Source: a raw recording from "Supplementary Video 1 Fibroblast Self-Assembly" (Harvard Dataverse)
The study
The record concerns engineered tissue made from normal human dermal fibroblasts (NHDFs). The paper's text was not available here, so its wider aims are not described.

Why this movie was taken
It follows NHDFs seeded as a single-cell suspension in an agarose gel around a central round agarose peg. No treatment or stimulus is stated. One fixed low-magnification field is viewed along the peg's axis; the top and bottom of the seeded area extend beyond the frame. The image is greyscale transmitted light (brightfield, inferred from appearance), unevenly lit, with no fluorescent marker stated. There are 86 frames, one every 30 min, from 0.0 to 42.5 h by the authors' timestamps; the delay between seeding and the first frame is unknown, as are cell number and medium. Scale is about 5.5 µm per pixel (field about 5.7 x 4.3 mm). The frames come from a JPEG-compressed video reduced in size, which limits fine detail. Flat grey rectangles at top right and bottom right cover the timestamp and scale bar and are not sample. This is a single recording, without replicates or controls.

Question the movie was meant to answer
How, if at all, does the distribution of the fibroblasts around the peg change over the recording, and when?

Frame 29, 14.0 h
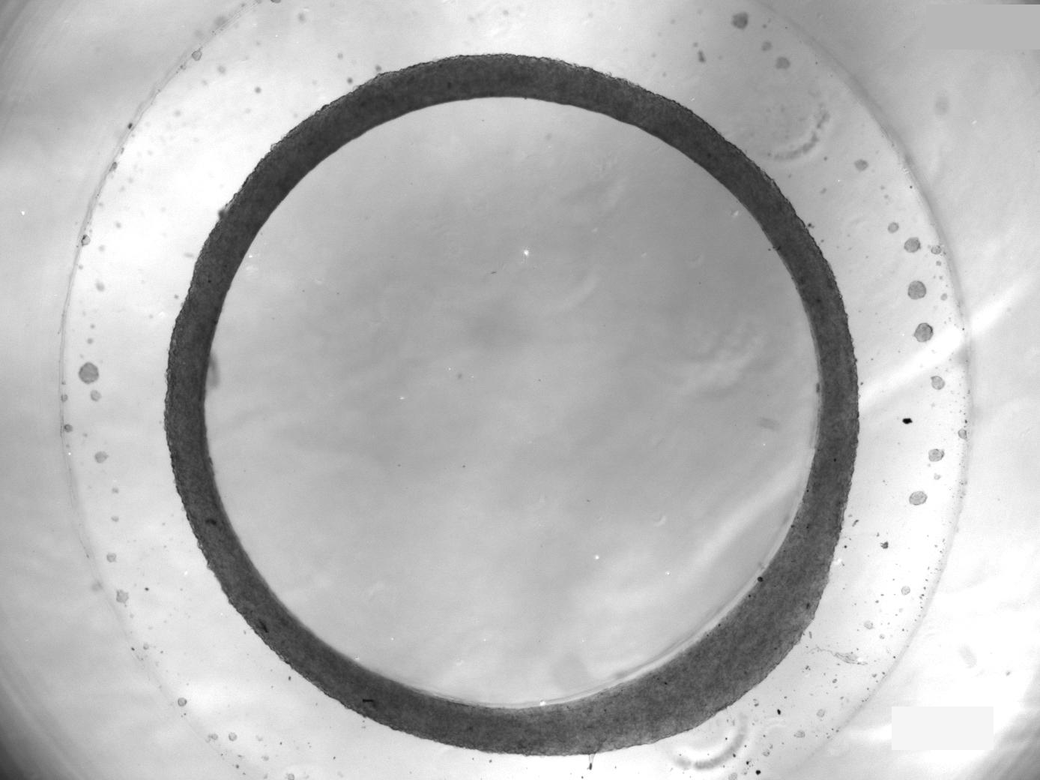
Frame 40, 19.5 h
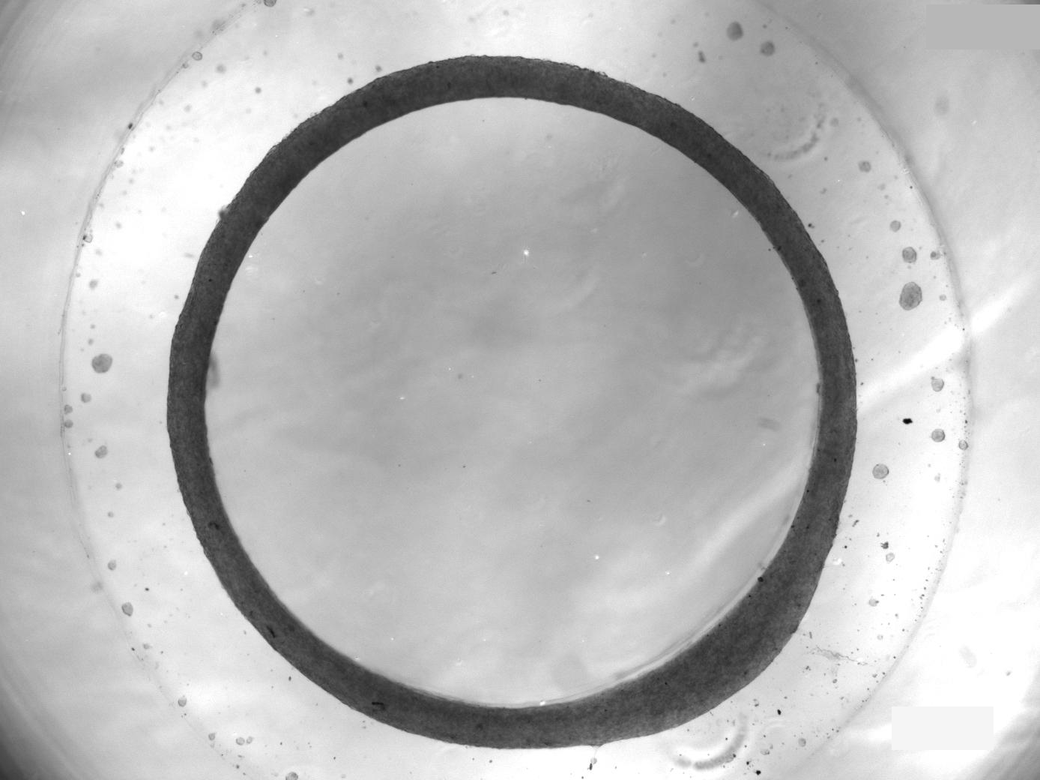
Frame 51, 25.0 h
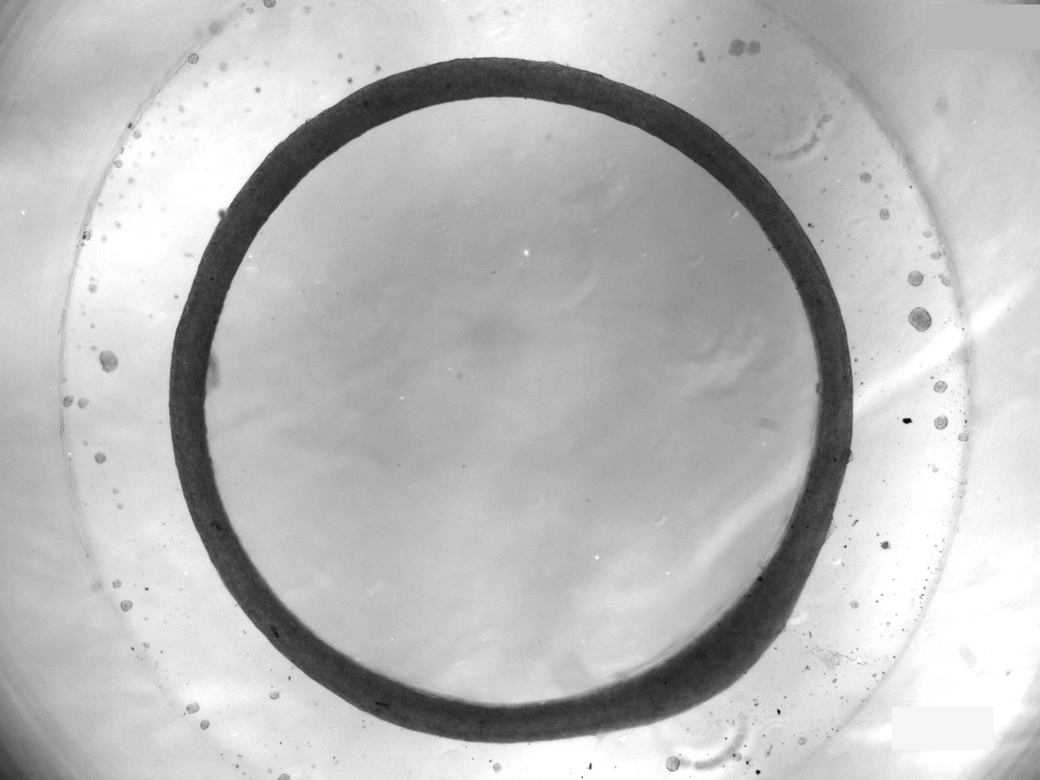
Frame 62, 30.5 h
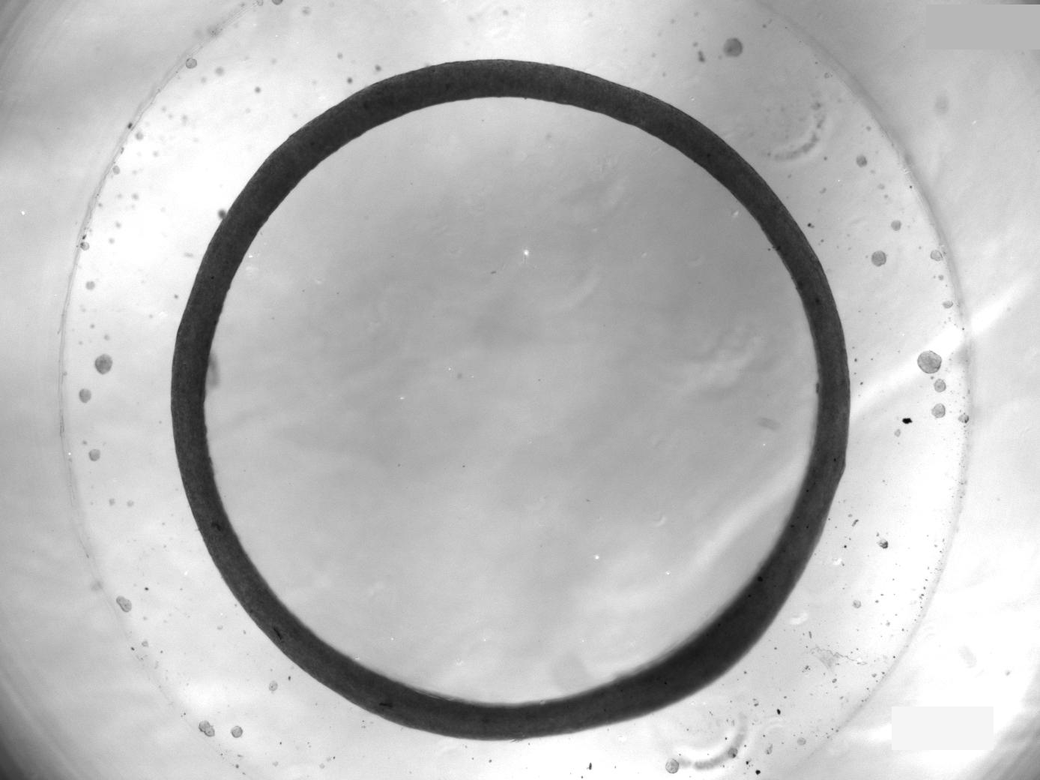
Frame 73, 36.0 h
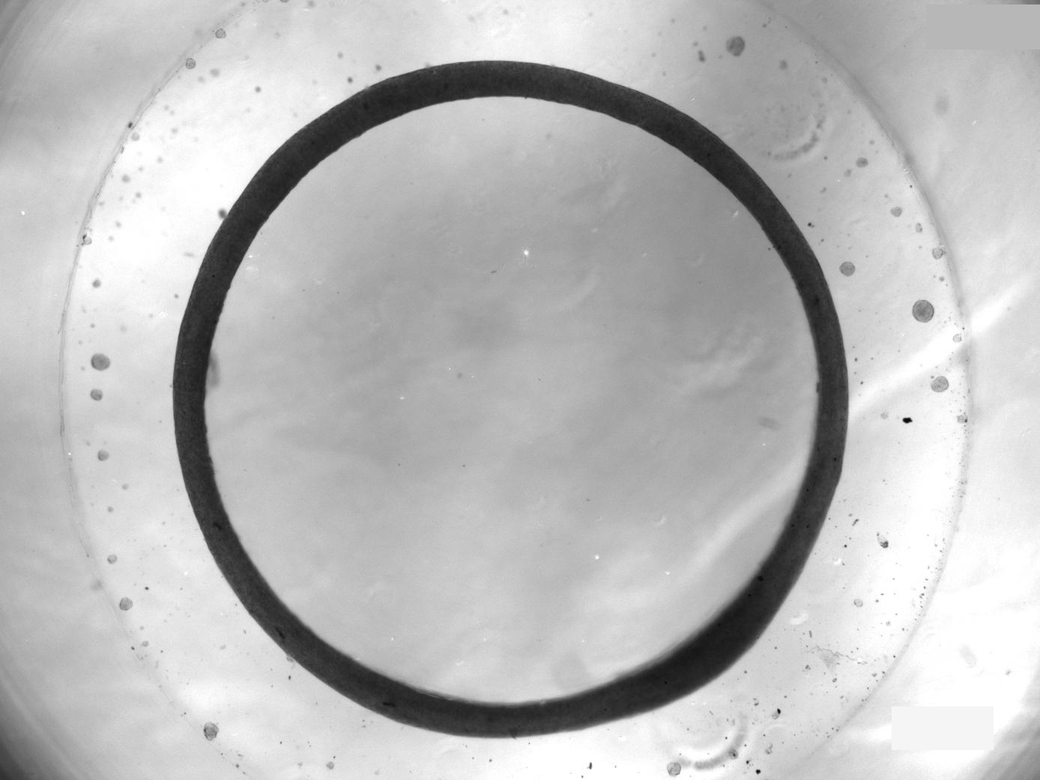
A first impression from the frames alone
Late burst of compaction in the bulge, coinciding with loss of anchorage. Seen: after many hours of slow narrowing the bulge retreats several times faster at about 24.5-27 h, darkens to become the darkest part of the ring, then nearly stops. Its inner edge looks soft and overlaps the peg margin afterwards. Two drawn-out attachments to the agarose are lost at about 24-25.5 h. Inference: release of pinned, stored tension may let the bulge finish the roll that stalled at about 8.5 h. Alternatively, rising contractility tore off the anchors. The soft edge suggests out-of-plane thickening or tipping.

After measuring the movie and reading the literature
Last flat stretch lifts, then quickly compacts
In one ring of skin fibroblasts tightening around a gel peg, the last flat stretch crept inward for many hours, went soft in focus as if lifting, and then pulled in about three times faster for some three hours while its last visible attachments to the gel came loose.

What cannot be tested comes first. This is one burst in one ring, with no z-stack, force measurement, tether cutting or second movie. The burst is seen; lifting, stored tension and cause are inferred.

Fibroblasts settled around the agarose peg pull into a ring that is narrow and dark within hours, except for a broad, pale sector at lower right. Its outer edge creeps inward at about 8 um/h, moves at about 24 um/h between 24 and 27 h, with one interval at 35, and then slows to about 1 um/h. Eleven of 90 angular bins take part, all within the bulge; the rest of the ring averages about 2 um/h. The result holds for six definitions of the edge, and no other comparable 3-h burst is found from frame 16 on. The peg does not move. A smaller pulse is present at frames 41-44.

Material is conserved: summed light attenuation changes by about 2% while the sector narrows and darkens. Light loss is not strictly linear in cell mass, so this excludes large cell loss only. Both bulge edges become soft, whereas left and top edges and floor specks stay sharp. In the 11 fast bins softening comes before the retreat, at frames 45-50 against 51-52. I read this as the tissue losing contact with the floor and then rounding up. Against it, weaker softening occurs in neighbouring sectors without a burst, in two bins it follows the retreat, and a thick rounded edge might look soft without lifting.

Three attachments are lost around this time: A at 23.5-24.5 h, B at 25-25.5 h, C at 27.5-28 h. Only B goes at the peak. Softening near A starts before A lets go, acceleration begins before B goes, and losing C has no visible effect. Tether rupture as the trigger is therefore not supported, though the fast arc does lie between A and C. The idea of a roll stalled since 8.5 h is weak, since the sector never stopped narrowing.

A two-dimensional projection could mimic part of this: tipping or riding up over the peg would shorten the seen width, and the inner edge does shift 22-28 um over the margin. The outer edge moves about three times as far, so this is unlikely to be all. JPEG compression and size reduction limit fine tether detail, and 30-min sampling limits event order; neither could make a local burst.

The nearest opened paper is PMC10008632, where contracting smooth muscle aggregates tear off and round up. What remains new is its apparent counterpart in one sector of a scaffold-free ring. The source paper was not readable.

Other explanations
1) Rising contractility tears off anchors. For: gradual acceleration, anchors lost during it. Against: bins away from the bulge do not speed up, so a rise would have to be local. About 0.35; compatible with peeling.

2) Bulge tips or rides up over the peg margin with little true compaction. For: inner edge moves 4-5 px over the margin and softens. Against: outer edge moves about three times farther and the tissue darkens. About 0.3 as a contribution; about 0.1 as the whole.

3) Soft edges come from the rounded, thicker section itself, not from lifting. For: a thick rounded edge blurs in transmitted light. Against: folded sectors at left and top stay sharp, but they are thinner by attenuation (about 20 vs 33), so this is not excluded. About 0.3.

4) Completion of a roll stalled since about 8.5 h. Against: it was creeping at about 8 um/h and darkening throughout; no fold line seen. About 0.15.

5) Drift, global refocus, lighting or time-base error. Against: peg still, far edges sharp, burst local. About 0.03.

6) Cell loss. Against: attenuation kept within about 2%, although light loss is not strictly linear in cell mass. About 0.03.

7) Peg yields. Against: peg spots beside the bulge move under 0.1 px. About 0.05.

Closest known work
Nearest: PMC10008632 (opened, passages read). Smooth muscle sheets contract to an aggregate still attached over its contour, part tears off the substrate, and the cluster rounds up; speed peaks when cells bridging an opening tear off, then falls. Same: contraction, tear-off, rounding, near standstill. Differs: smooth muscle on fibronectin-coated glass, whole clusters, no peg or agarose. Left as new: only that a similar sequence appears in one sector of a scaffold-free fibroblast ring on agarose.

PMC6650198 (opened, passages read): anchored fibroblast collagen matrices freed by hand recoil fast, within about 10 min, then slowly. Differs: deliberate release, collagen, minutes.

PMC6308197 (opened, passages read): fibroblast-like rods in agarose moulds contract; imaged at 0, 2, 6, 24 h, too sparse for a burst.

PMC6429709 (opened, passages read): gingival fibroblast toroids; no formation time-lapse in the passages read.

PMC6018151, PMC13274700 (not opened, search abstracts): buckling of contractile actomyosin sheets; contraction of fibroblast sheets on detachment.

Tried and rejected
First peg fit (15 px residual) redone (median 1.9 px). Edge tracking before about frame 13 in a check failed in pale tissue and is not used. Radial texture tracking was dominated by fixed specks, so sliding cannot be told from shortening. Automated tether and anchor darkness was contaminated by the moving ring edge; attachment times are by eye at 30-min steps. A further crop aimed at tether A missed it and shows nothing useful. Bulge texture contrast fell with brightness, so edge gradients were used. The statement in my first draft that focus was lost only in the bulge was wrong: weaker softening spreads to about 0-116 deg. Summed attenuation at 44-54 deg rose about 40% from frame 18 to 48: cell inflow or non-linear light loss, unresolved.

